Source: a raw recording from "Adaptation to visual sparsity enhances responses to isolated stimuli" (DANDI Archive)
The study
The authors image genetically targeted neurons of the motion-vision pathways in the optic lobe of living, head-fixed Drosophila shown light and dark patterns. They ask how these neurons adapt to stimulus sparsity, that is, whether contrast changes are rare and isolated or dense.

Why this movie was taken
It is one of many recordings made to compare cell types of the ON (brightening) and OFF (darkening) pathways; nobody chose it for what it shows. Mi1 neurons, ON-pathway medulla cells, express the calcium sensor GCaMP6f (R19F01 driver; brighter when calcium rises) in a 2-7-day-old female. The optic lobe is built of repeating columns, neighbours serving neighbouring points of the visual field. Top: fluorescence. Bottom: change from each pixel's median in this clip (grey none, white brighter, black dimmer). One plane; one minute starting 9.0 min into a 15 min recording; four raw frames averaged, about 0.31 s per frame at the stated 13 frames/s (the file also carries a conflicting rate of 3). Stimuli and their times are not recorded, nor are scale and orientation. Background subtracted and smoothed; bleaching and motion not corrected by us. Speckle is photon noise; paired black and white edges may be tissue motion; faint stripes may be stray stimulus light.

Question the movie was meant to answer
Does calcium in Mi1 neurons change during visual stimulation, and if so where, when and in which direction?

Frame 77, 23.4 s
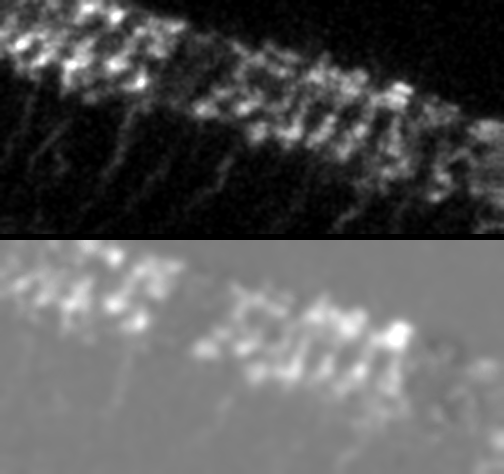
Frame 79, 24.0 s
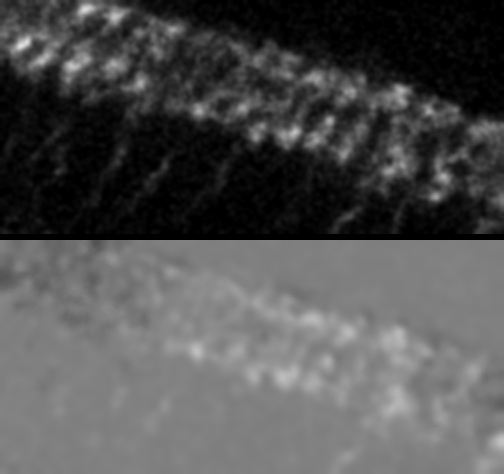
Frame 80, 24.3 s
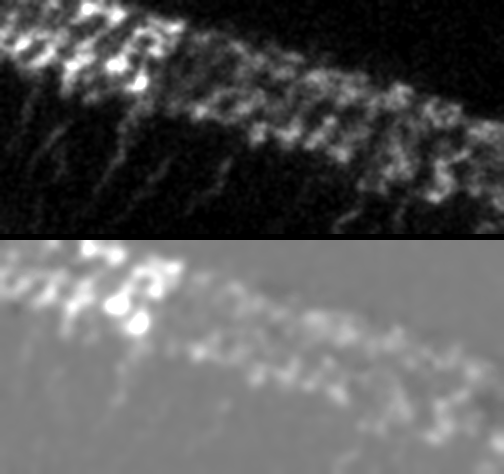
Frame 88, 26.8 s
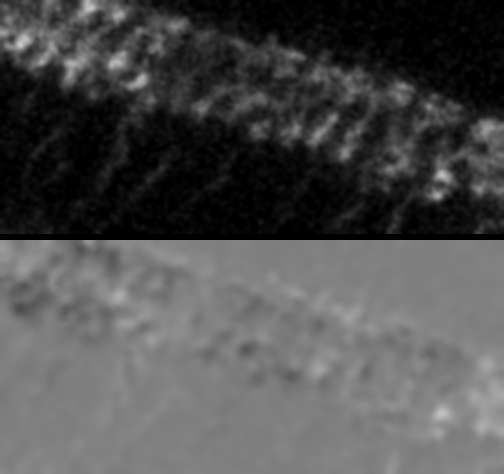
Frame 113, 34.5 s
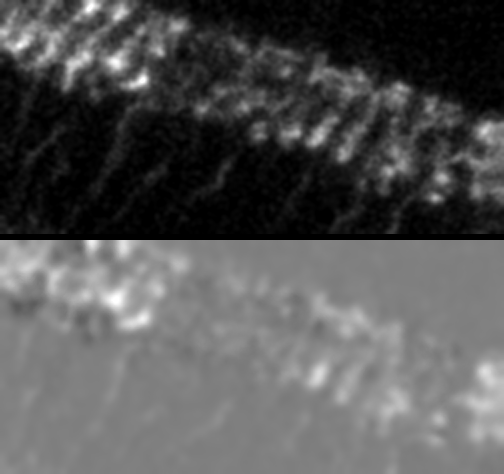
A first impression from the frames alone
Mi1 groups respond most strongly when neighbouring columns stay quiet or lose calcium. Seen: the cells past the gap give their largest response at 49.5 s, when neighbours on both sides stay out and the bright end is depleted. When the same stretch responds as part of a long run (7.7, 23.4, 52.6 s), its gain looks smaller. The bright end likewise gains more at 24.3 s (middle barely adding) and 44.6 s (middle below median) than at 14.8 or 23.4 s, when a second stretch rose with it. Established: antagonistic surrounds have been reported for Mi1 elsewhere. Inference: the response may depend on how much of the surrounding map brightens at once, which would be a spatial counterpart of the sparsity question. Different step sizes, prior light history or indicator nonlinearity could also explain it.

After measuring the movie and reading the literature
Quiet neighbours do not generally boost Mi1 responses
One patch of fly visual neurons gave its biggest calcium rise while its neighbours were quiet or dim, but over the whole minute (and in two other flies) rises with quiet neighbours were not generally larger, so the proposed rule is not supported, although a modest effect of neighbours cannot be ruled out without knowing the stimulus.

The test this claim needs, an identical light step with bright, grey and dark surrounds, cannot be run: the stimulus is not recorded. What follows is unmatched for stimulus.

Mi1 neurons report local brightening column by column. The first reader saw cells past a quiet gap flare at 49.5 s while neighbours were silent or depleted, and proposed that Mi1 groups respond most when neighbours are quiet.

The flare is real. Three of the four bins past the gap have their largest rise then; the core two reach 2.46 and 2.29 times median, against 1.5-1.8 at 7.7 and 23.4 s, with the bright end at 0.34-0.45 of median. Unregistered pixels agree. An isolated event at 53.2 s is also one bin's largest rise.

As a rule it fails on count. In this clip, 101 isolated rises could be matched to joint rises in the same bin at the same starting level; 32 were larger, 69 were not. Over 551 events, rise size correlates weakly and positively with neighbour change (about +0.2; 19 of 24 bins positive). Against my reading: this vanishes for large rises (medians 0.64 and 0.64, n=33 and 57), is weaker in the second half, and five bins are negative. So the clip shows no quiet-neighbour advantage, not a firm opposite rule. In two other Mi1 flies, isolated rises were larger in 2 of 50 and 4 of 35 matched cases, but those clips hold wide flashes and more movement.

The named examples also weaken when measured from the pre-event level. For the core bins, the steepest steps are 215, 217 and 239 at 49.5, 7.7 and 23.4 s; rise over starting level is 1.10, 1.30 and 1.00. Absolute rise still favours 49.5 s (382, 311, 239). The bright end rises 319 with the middle active (23.4 s) and 319 with it quiet (44.6 s); 24.3 s rides on an earlier response with the middle above median.

Processing matters: the lower panel subtracts each pixel's clip median, exaggerating events that start high, and four-frame averaging may understate brief ones. The maxima are those of one minute in fifteen.

Mechanism is untested. A surround is not excluded: moderate synthetic suppression leaves the correlation positive. Ordinary retinotopic ON responses to unequal steps, hand-picked, is the likeliest account (inference, about 70%). The nearest paper opened, PMC13211874, already shows multicolumnar C2 inhibition limiting Mi1 peak responses. The source abstract reports sparsity adaptation for isolated stimuli; its full text was not found. Nothing new is established beyond one unexplained large event.

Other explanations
1. Antagonistic or normalising surround adding to the 49.5 s peak (about 20%). For: largest absolute rise and level of bins 10-12 with both flanks low. Against: equal onset step, higher rise/pre at 7.7 s, no excess in matched events (32 of 101). Not excluded: in the positive control, imposed divisive suppression of k=0.3 and 0.6 still left r=+0.18 and +0.14; only k=1.0 brought it near zero (+0.03). The test is insensitive to moderate suppression.
2. Sparsity or temporal adaptation as in the source abstract. Untestable here without stimulus history.
3. Residual calcium and GCaMP nonlinearity: a likely contributor at 24.3 s (pre 389 against 250 at 23.4 s), possible at 49.5 s (pre 331), weaker for 44.6 s (339, below the region's median). Not tested separately.
4. Display and averaging. The bottom panel shows change from the clip median, so an event starting above its dim level looks bigger than one starting below it; this produces part of the apparent contrast. Averaging four raw frames (0.31 s) can split a brief onset over two frames and understate a short event such as 7.7 s; raw frames were not available, so untested. One minute of 15 was read, so 'largest' holds only for this clip.
5. Motion, saturation, splice: under 3% for the events themselves (71 saturated px at frame 162, 403 at frame 80, no duplicate frames). Saturation could slightly clip the 24.3 s peak.

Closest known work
Nearest, PMC13211874 (opened, passages): Mi1 GCaMP6f with flashes and ternary bars; Mi1 receptive field FWHM about 16 deg; silencing multicolumnar GABAergic C2 raises the Mi1 peak ON response without altering spatial structure; a centre-surround role for C2 is suggested, citing Arenz 2017 and others (not opened). Same: Mi1 gain is under inhibition by cells pooling neighbouring columns. Differs: controlled stimuli; no isolated-versus-joint comparison in the passages read.
PMC11450186 (opened, passages): spatially pooled divisive luminance gain control, in Tm1/Tm9.
PMC8371135 (opened, passages): centre-surround in Tm9, sharpened by an octopamine agonist; not Mi1.
PMC7016054 (not opened; abstract): divisive normalisation model at the photoreceptor-amacrine layer.
Left as new: nothing established; one unexplained large event.

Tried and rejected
- Regression of each bin's frame change on flank change and level: median coefficients positive at every distance, only 0-3 bins negative for flank change. Not main evidence; shared stimuli dominate.
- Region-only event correlations: past the gap r=+0.25, p=0.43, n=12; bright end r=+0.42, p=0.03, n=27. Opposite in sign to the claim, but events share time and the first is underpowered.
- Synthetic surround control: only strong suppression detectable.
- Re-binning, higher threshold, half-clip and pre-matched tests: these removed my earlier broader wording that rises are generally larger with active neighbours; among large rises there is no difference in the main clip.
- Stimulus-matched and raw-frame tests: not possible here.
- L3 movies: opened, not quantified.

